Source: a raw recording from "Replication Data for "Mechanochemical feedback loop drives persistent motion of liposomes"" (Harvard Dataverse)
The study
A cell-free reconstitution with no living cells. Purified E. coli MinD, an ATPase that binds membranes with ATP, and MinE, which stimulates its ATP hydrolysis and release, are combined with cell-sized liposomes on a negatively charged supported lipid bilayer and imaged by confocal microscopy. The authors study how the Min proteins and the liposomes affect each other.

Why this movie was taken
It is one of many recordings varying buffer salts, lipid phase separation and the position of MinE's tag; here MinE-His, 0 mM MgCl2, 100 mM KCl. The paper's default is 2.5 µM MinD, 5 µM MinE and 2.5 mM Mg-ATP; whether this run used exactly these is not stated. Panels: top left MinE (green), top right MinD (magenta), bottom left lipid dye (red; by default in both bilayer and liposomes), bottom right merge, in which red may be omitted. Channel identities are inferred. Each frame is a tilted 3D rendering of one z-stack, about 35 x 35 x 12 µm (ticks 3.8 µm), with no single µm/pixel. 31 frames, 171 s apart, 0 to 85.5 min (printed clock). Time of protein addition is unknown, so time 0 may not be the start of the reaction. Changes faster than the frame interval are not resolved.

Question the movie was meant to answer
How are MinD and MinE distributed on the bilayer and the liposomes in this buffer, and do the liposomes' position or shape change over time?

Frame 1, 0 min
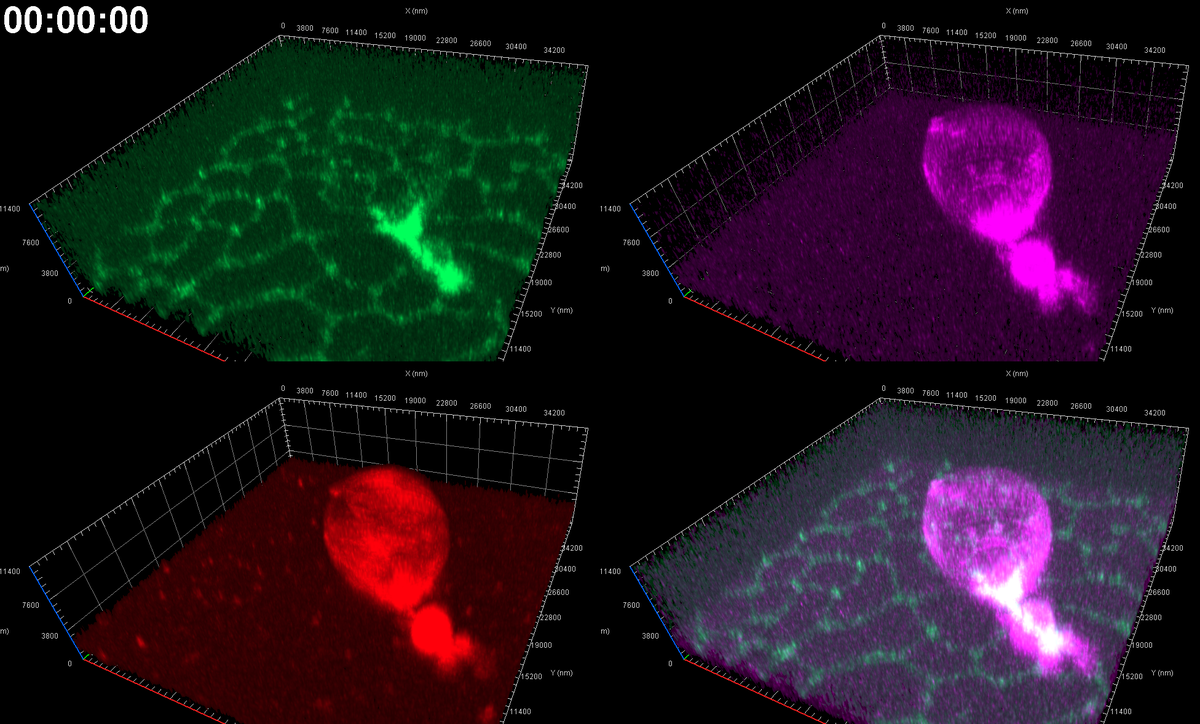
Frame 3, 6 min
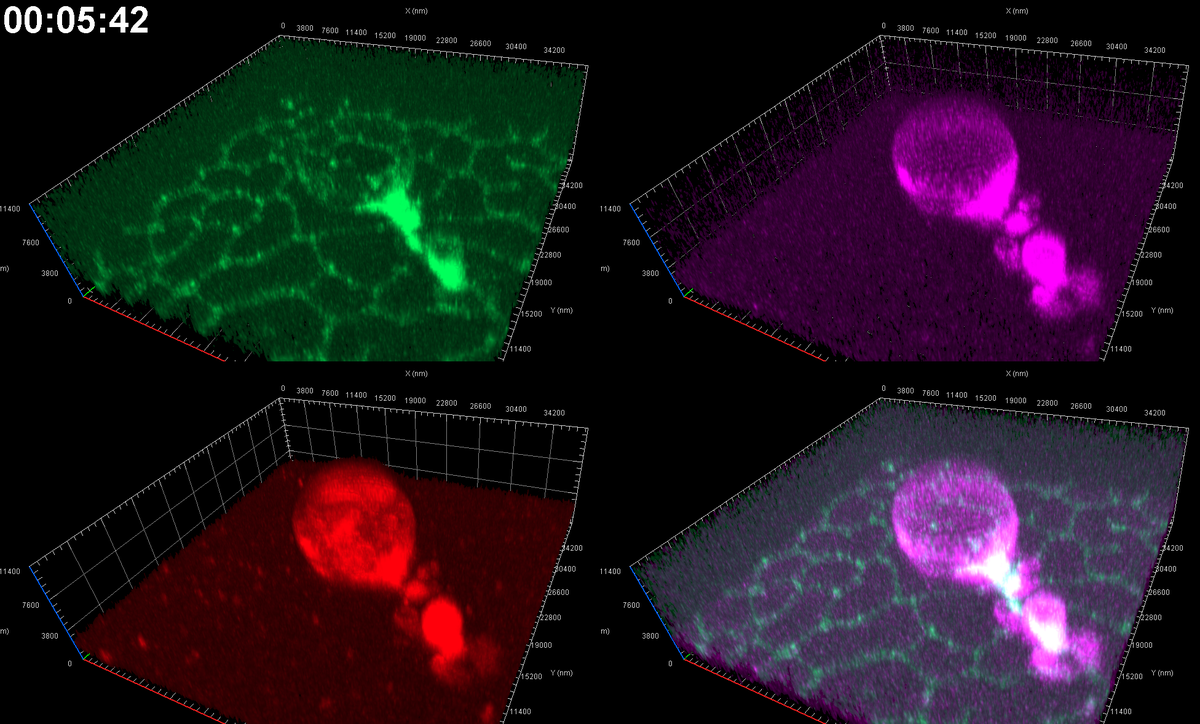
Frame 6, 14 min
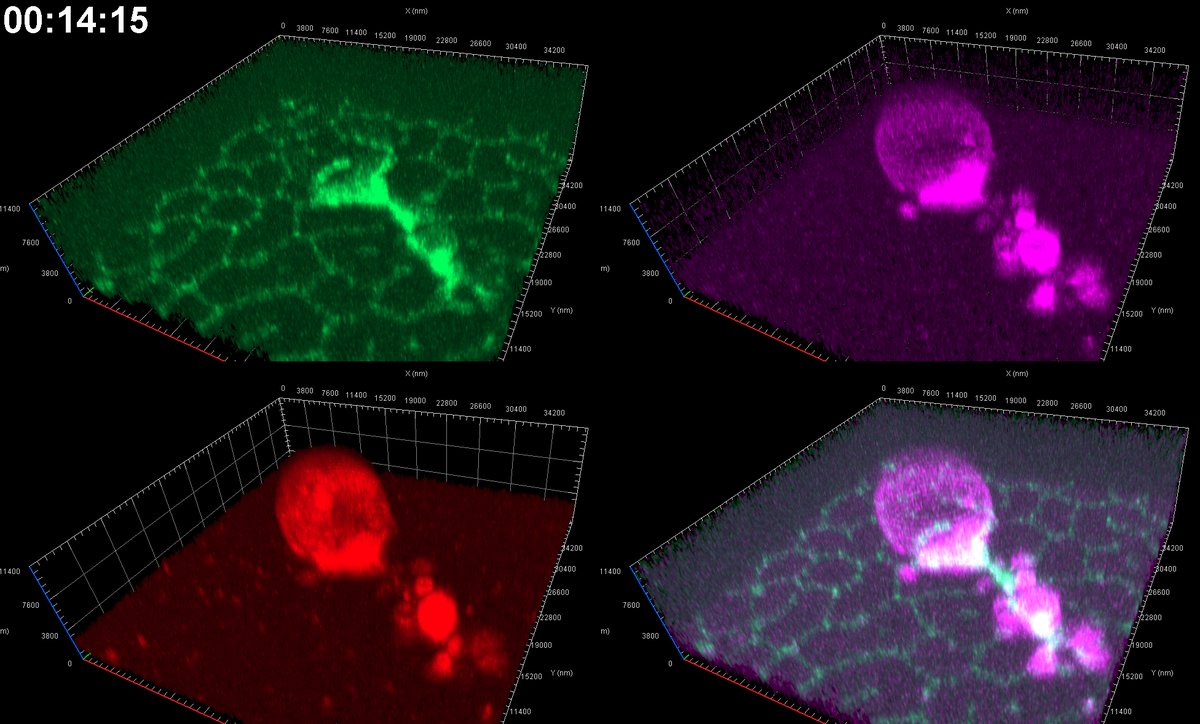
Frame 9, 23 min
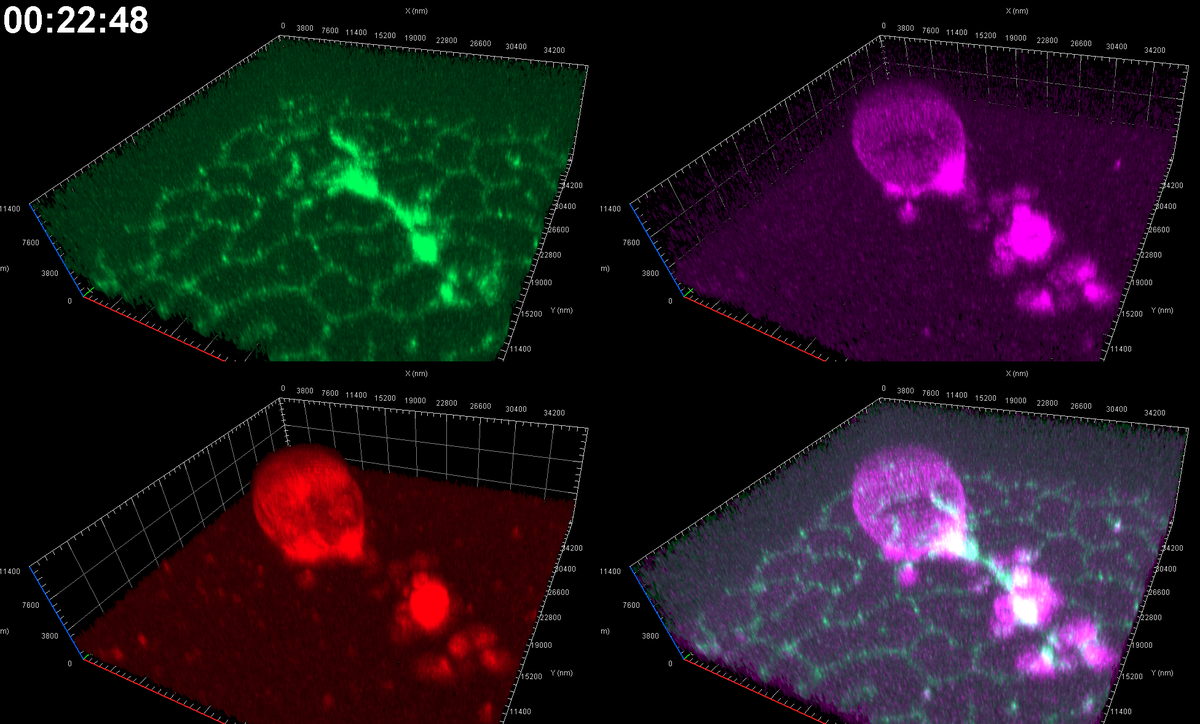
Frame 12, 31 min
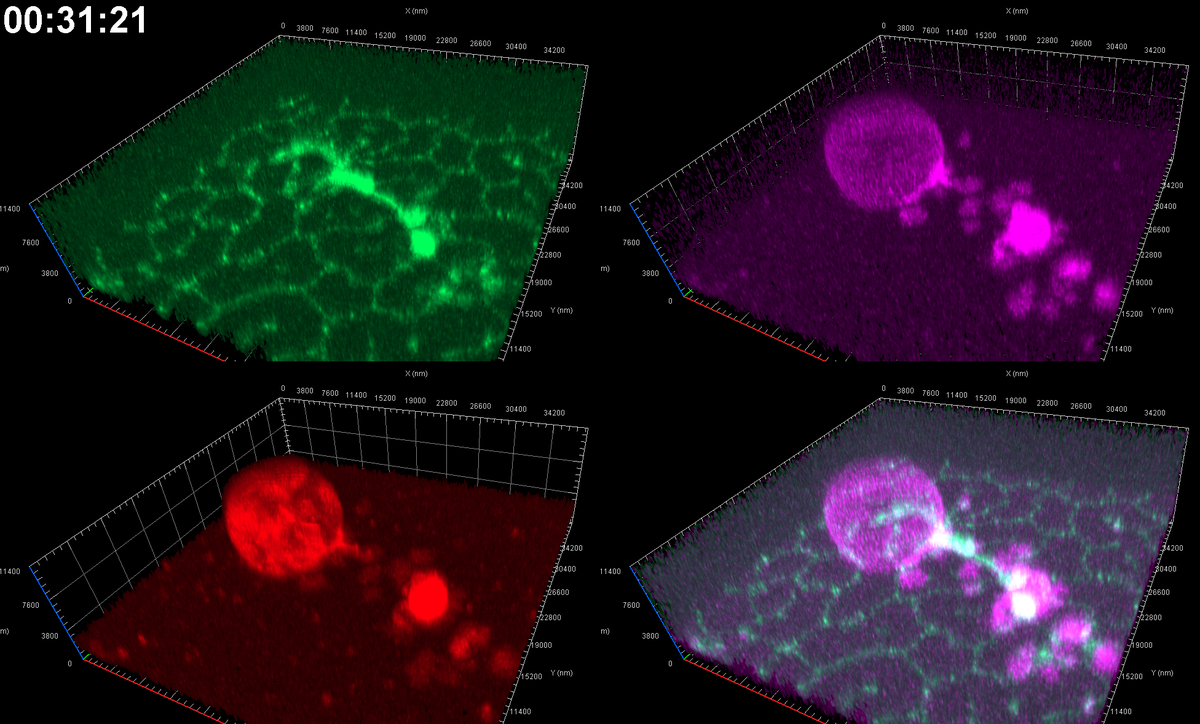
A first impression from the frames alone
MinE stays on the liposome's trailing side through a change of course, then closes into a ring only after the liposome stops. Frames: MinE is concentrated behind the body while it leaves the small vesicles (0-23 min). MinE forms a trailing arch and hooked band after the sideways turn (28-43 min), then separate arms that reach forward (46-54 min). The arms close into a loop by about 60 min, after the body halted near 51 min. Known: MinE drives MinD release, so unequal MinE could make attachment unequal. Inference: broken symmetry of MinE around the contact could bias motion and symmetric closure could remove the bias. Equally, MinE may passively mark the contact rim. The background does not describe a link between polarity and motility.

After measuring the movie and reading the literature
MinE can ring a liposome after it stalls
An artificial membrane bubble creeps across a protein-coated membrane with the bacterial protein MinE beside or behind it, and after it stalls the MinE closes into a ring that shrinks, though other stalls in the same dataset happen without a ring.

What is missing comes first: no movie opened images the contact area, removes ATP or MinE, or carries tracer beads, so cause cannot be tested. The source paper's text was not available either.

A liposome about 11 um wide moves over a bilayer carrying a MinE network. With the printed grid as a ruler I tracked it and flattened the MinE view. The network barely shifts, so the motion is real.

MinE lies to the side and rear for the first 20 min, and almost exactly behind from 23 to 51 min, through the turn (mean cosine -0.97; shift test). This is one liposome in a tilted rendering, and parallax affects the early angle most. About half of the arch stays fixed on the bilayer. It is a track, and any track lies behind its maker. Only the arms at the contact are informative.

Forward motion ends at 51-54 min. A front segment joins the arm tips at 54 min (by eye) and a closed loop is measurable at 57 min. The body slips back 1.7 um toward the MinE, then stays put, while the hole shrinks from 15 to about 1 um2 and the outer edge retracts.

Four of five other movies show MinE behind the liposome; three of those four beat a shift null. Stalls are less uniform. Of five stalls after motion in three movies, two have a measured ring, one has a ring seen by eye only, and two have none: the main liposome's near-pause at 31-37 min and a 65 min standstill in Combined-13981 with one-sided MinE. Where a ring forms it follows slowing (two of two measured, plus the by-eye case), and its hole shrinks in three of three measured rings, though focus could contribute in Combined-13981. In that movie two rings opened as motion restarted, within one frame, so order is unresolved.

So unequal MinE is not enough for motion, and ring closure is not needed for a stall. The lag evidence is mixed: MinE seems to lead in the main movie (one turn), whereas three other movies lean to velocity leading and one is flat. I read MinE as lining the contact edge and sometimes sealing it after motion fails. That the ring then brakes the body is a guess; leftover lipid tethers could pull it back.

The nearest paper opened, PMC12378535, cites continuous Min-driven vesicle motion by a mechanochemical feedback loop. The dataset's own title says the same, and its Fig-4 movie shows rear MinE. What may be new is only the contracting ring in some stalls, and that may already be in the unread paper.

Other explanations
1. MinE asymmetry drives and steers and closure stops motion (0.2). For: in the main movie earlier MinE direction fits later velocity better (-0.83 at +6 frames, -0.49 at -6), one turn only; both 13981 rings open as motion restarts. Against: closure comes after slowing; 2 stalls with asymmetric MinE; in 3364-1, 15944 and 13981 the lag curve leans to velocity preceding MinE (-2 against +2 frames: -0.86/-0.60, -0.52/-0.34, -0.74/-0.56); Fig-4 is flat.
2. Passive marking (0.35, overlaps the best explanation). Tracks left on the bilayer lie behind anything that moved, and a body slipping off a fixed ring makes body-relative MinE asymmetric by construction; the 13981 'opening' is within one frame of the jump, so order is unresolved. For: stationary half of the arch, lag leaning. Against: arms advance with the body, and rings contract after it stops.
3. Leftover membrane tethers pull the body back (0.3 as a contributor). For: lipid tail and vesicles behind it, retreat toward MinE; lipid threads in Fig-4. No tension measure.
4. Drift, rendering or focus alone (<0.05 for the main movie; higher for 13981 ring size).

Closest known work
Nearest opened: PMC12378535. Its introduction cites Min waves on a 2D substrate driving continuous GUV motion by a mechanochemical feedback loop, beside asymmetric adhesion; its own data are light-switched adhesion on bilayers, where lost adhesion asymmetry limits directional motion. Same principle; no Min data, no ring. 
PMC7986748 (opened by passages): Min oscillations spread and deform adhering flat vesicles, and MinE sits at the rear of MinD zones. Same proteins; in the passages read, no travelling liposome and no ring at a contact.
PMC6823393, PMC12080341 (abstracts only): Min deformation of liposomes; vesicle haptotaxis.
Source paper: not opened. Left as possibly new: only the closing, contracting MinE ring in some stalls, and its reopening.

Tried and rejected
First segmentation merged body and small vesicles in frames 1-3 (false 6.4 um jump); fixed in a check. Sector-closure index in 13981 did not separate rings from arcs (0.63 against 0.67), rejected. Hole test found the 13981 rings but only stray 0.4-0.5 um2 hits in 15944 although a closed shape is visible at frames 72-80, so its null there does not count. Median step per frame in 13981 is only 0.17 um (ring) against 0.28 (open) and stays 0.26 in the final open standstill, i.e. mostly jitter; window net displacement was used instead. Circular-shift tests use autocorrelated single tracks, so p values are indicative only. 3364-1 after about frame 10 is weakened by focus drift.

